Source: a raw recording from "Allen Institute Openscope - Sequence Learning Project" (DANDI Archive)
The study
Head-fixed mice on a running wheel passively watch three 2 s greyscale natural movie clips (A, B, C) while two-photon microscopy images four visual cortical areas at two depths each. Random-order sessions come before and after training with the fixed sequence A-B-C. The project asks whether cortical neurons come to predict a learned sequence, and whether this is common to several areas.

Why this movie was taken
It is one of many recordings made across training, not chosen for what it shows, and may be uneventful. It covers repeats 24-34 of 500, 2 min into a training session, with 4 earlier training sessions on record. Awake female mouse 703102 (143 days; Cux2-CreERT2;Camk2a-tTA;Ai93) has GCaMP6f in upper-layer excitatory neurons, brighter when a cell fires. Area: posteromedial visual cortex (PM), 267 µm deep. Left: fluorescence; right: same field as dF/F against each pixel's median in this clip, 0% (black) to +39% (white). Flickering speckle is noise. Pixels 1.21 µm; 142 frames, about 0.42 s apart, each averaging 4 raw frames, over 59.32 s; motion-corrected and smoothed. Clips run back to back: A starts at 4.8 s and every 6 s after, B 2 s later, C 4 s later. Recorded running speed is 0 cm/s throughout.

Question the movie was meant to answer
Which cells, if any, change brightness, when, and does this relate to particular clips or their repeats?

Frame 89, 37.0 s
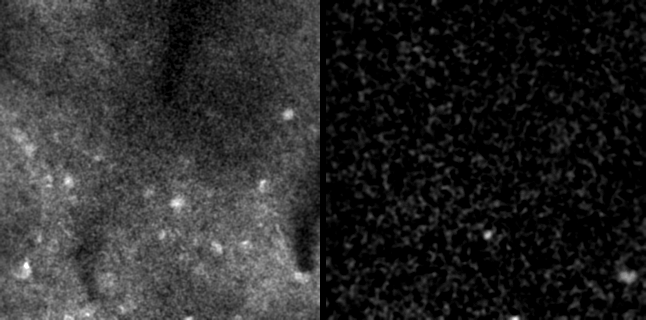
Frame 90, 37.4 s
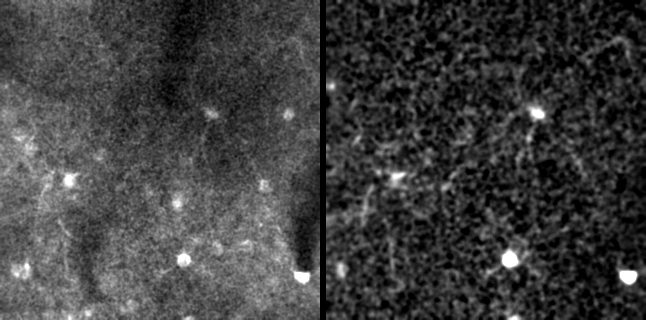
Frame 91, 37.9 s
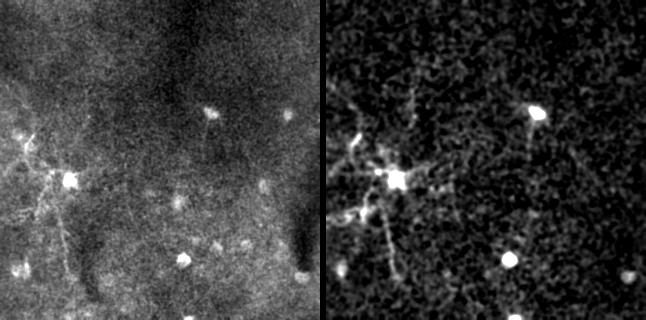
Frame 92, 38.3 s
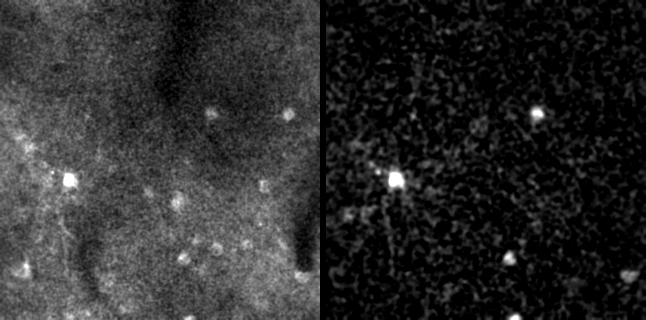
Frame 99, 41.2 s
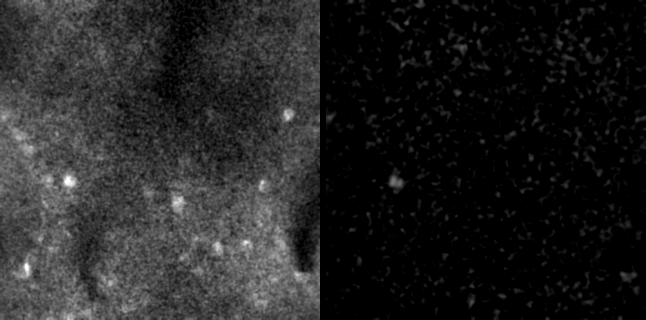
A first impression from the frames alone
Processes light before or with a partly active soma, fill, then clear before it. At 37.4 s several processes on the left are faintly lit while the soma is raised mainly along one edge. At 37.9 s soma and tree are bright together. By 38.3 s the tree has nearly faded while the soma stays saturated, and the soma then declines over about 3 s. The same cell fires at 43.8 s without a visible tree. Back-propagating spikes and faster dendritic clearance are established explanations for the later phase. The early process signal could instead be a dendritic calcium event that precedes strong somatic output (inference). A slight focus change is a real rival, because the central soma dims at this time.

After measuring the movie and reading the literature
Cell body and branches brighten together; branches fade first
A visual-cortex neuron and fine branches around it brighten in the same 0.4 s frame, and the branches fade within about a second while the centre of the cell body stays bright for longer, as ordinary spiking is expected to look; no event examined showed branches lighting a frame before the cell-body centre, though a lead of up to about 0.1 s, or some help from a slight focus shift, cannot be excluded.

What could not be tested comes first. Each frame averages four raw frames over 0.42 s, the display clips the soma core, and there is no z-stack. Order within frame 90, the core's true peak, and ownership of the processes are therefore untested, and the focus check came out partly against the simple reading.

At 37.4-38.3 s one upper-layer PM neuron lights together with processes that radiate from it. The tree is 14.5 sd above baseline at frame 90 and reaches 28.5% at frame 91, and local surround does not account for it. In frame 89 tree and soma are both at baseline. In frame 90 the tree has 0.42 of its frame 91 value and the soma rim 0.35; the difference, 0.07, leans towards the branches but its interval, -0.08 to 0.22, includes zero and would permit a lead near 0.1 s under assumed kinetics. The lower-left branch is highest, 0.46. The core is up 27% at once in the unclipped right panel, so the idea of a soma lit only along an edge fails; the brighter upper side persists in later frames.

Clearance is clearer. By frame 93 the tree holds 0.08 of its peak and the rim 0.25 (difference -0.17, interval -0.31 to -0.01), while the core stays at 34% or more to frame 96. The proximal left process clears no faster than the rim. At 43.8 s the soma rises 20% and the tree 1.5%, sd 0.8.

Across eight tree events in six cells, four movies and three mice, all picked for a visible tree, the tree precedes the core in 0 of 8, starts with it in 7 of 8, and is lost before it in 8 of 8. It is lost before the rim in 6 of 8 with two ties, and crosses threshold one frame before the rim in 2 of 8.

Focus remains a rival. Central-soma dimming is absent in frames 90-91, lateral shift is at most 0.15 px, and landmark contrast is normal at frame 91. Yet it is fifth lowest of 142 at frame 90, and template correlation drops about 4 sd in both frames without following background level. A broad activation at that time might cause this; a slight axial shift might too.

Spikes invading the dendrites is the likeliest cause (inference). The nearest paper opened, PMC6974354, reports slower somatic than dendritic kinetics and high coupling. Averaging and clipping could produce the apparent early branches and partial soma, but not the faster loss of the tree. The finding is ordinary.

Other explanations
A small axial shift that helps make the tree visible in frames 90-91 (about 10%). For: template correlation down 4.3 and 4.2 sd, not explained by background level; landmark contrast 5th lowest of 142 at frame 90. Against: landmark contrast is normal at frame 91 when the tree is brightest; no lateral shift; similar trees in other cells and movies. The population rise at that time (background up 5-7%; 12 and 14 bright spots against a median of 3) could also lower the correlation (inference). The landmark test is weak.
Dendritic calcium event first, then somatic output (about 6%). For: sign of the share difference, higher lower-left share, core clipped, order within 0.42 s unresolved; tree one frame before the rim in 2 of 8. Against: 0 of 8 before the core; both at baseline in frame 89; the CI includes zero.
Processes of other cells or cross-talk from another plane (about 4%). For: several cells active together, no z-stack. Against: branches converge on this soma.

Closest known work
PMC6974354 (passages opened), nearest: awake mouse V1, layer 5, GCaMP6s, soma, trunk and tuft. Same: high somato-dendritic coupling; states that rise and decay were slower in the soma than in the dendrites; about 40% of somatic transients decay before the tuft and 1.4% of tuft events lack a somatic event. Differs: layer 5 apical dendrites in V1; here upper-layer PM and in-plane processes. Left as new: only another area and layer, with few events.
PMC6664352 (passages opened): review; dendritic calcium as a readout of back-propagating spikes.
PMC9795003 (passages opened): cultured hippocampal neurons, calcium develops faster in dendrites, larger and slower in the soma. Differs: in vitro, Fura-2.
PMC8979587 (abstract only): branch-dependent failure of back-propagating spike calcium in mouse layer 2/3 cells.
PMC1950097 (abstract only): somatic calcium signals can enter the nucleus.

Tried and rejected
My first claim of no lead at tens of ms was too strong: the locally corrected interval allows about 0.1 s. One-edge soma onset: clipping and a top bias that persists. Central-soma dimming: absent in frames 90-91. Background level as the cause of the correlation drop: rejected (r = -0.01). Neuropil around the tree as the source of its signal: rejected, surround 0.5% and 2.7% in frames 90-91. Second active cell (210,112): no tree pixels found. Same cell in 15712: none; in 15696 one soma event (12.4%) with tree 5.3% (sd 2.2), inconclusive.

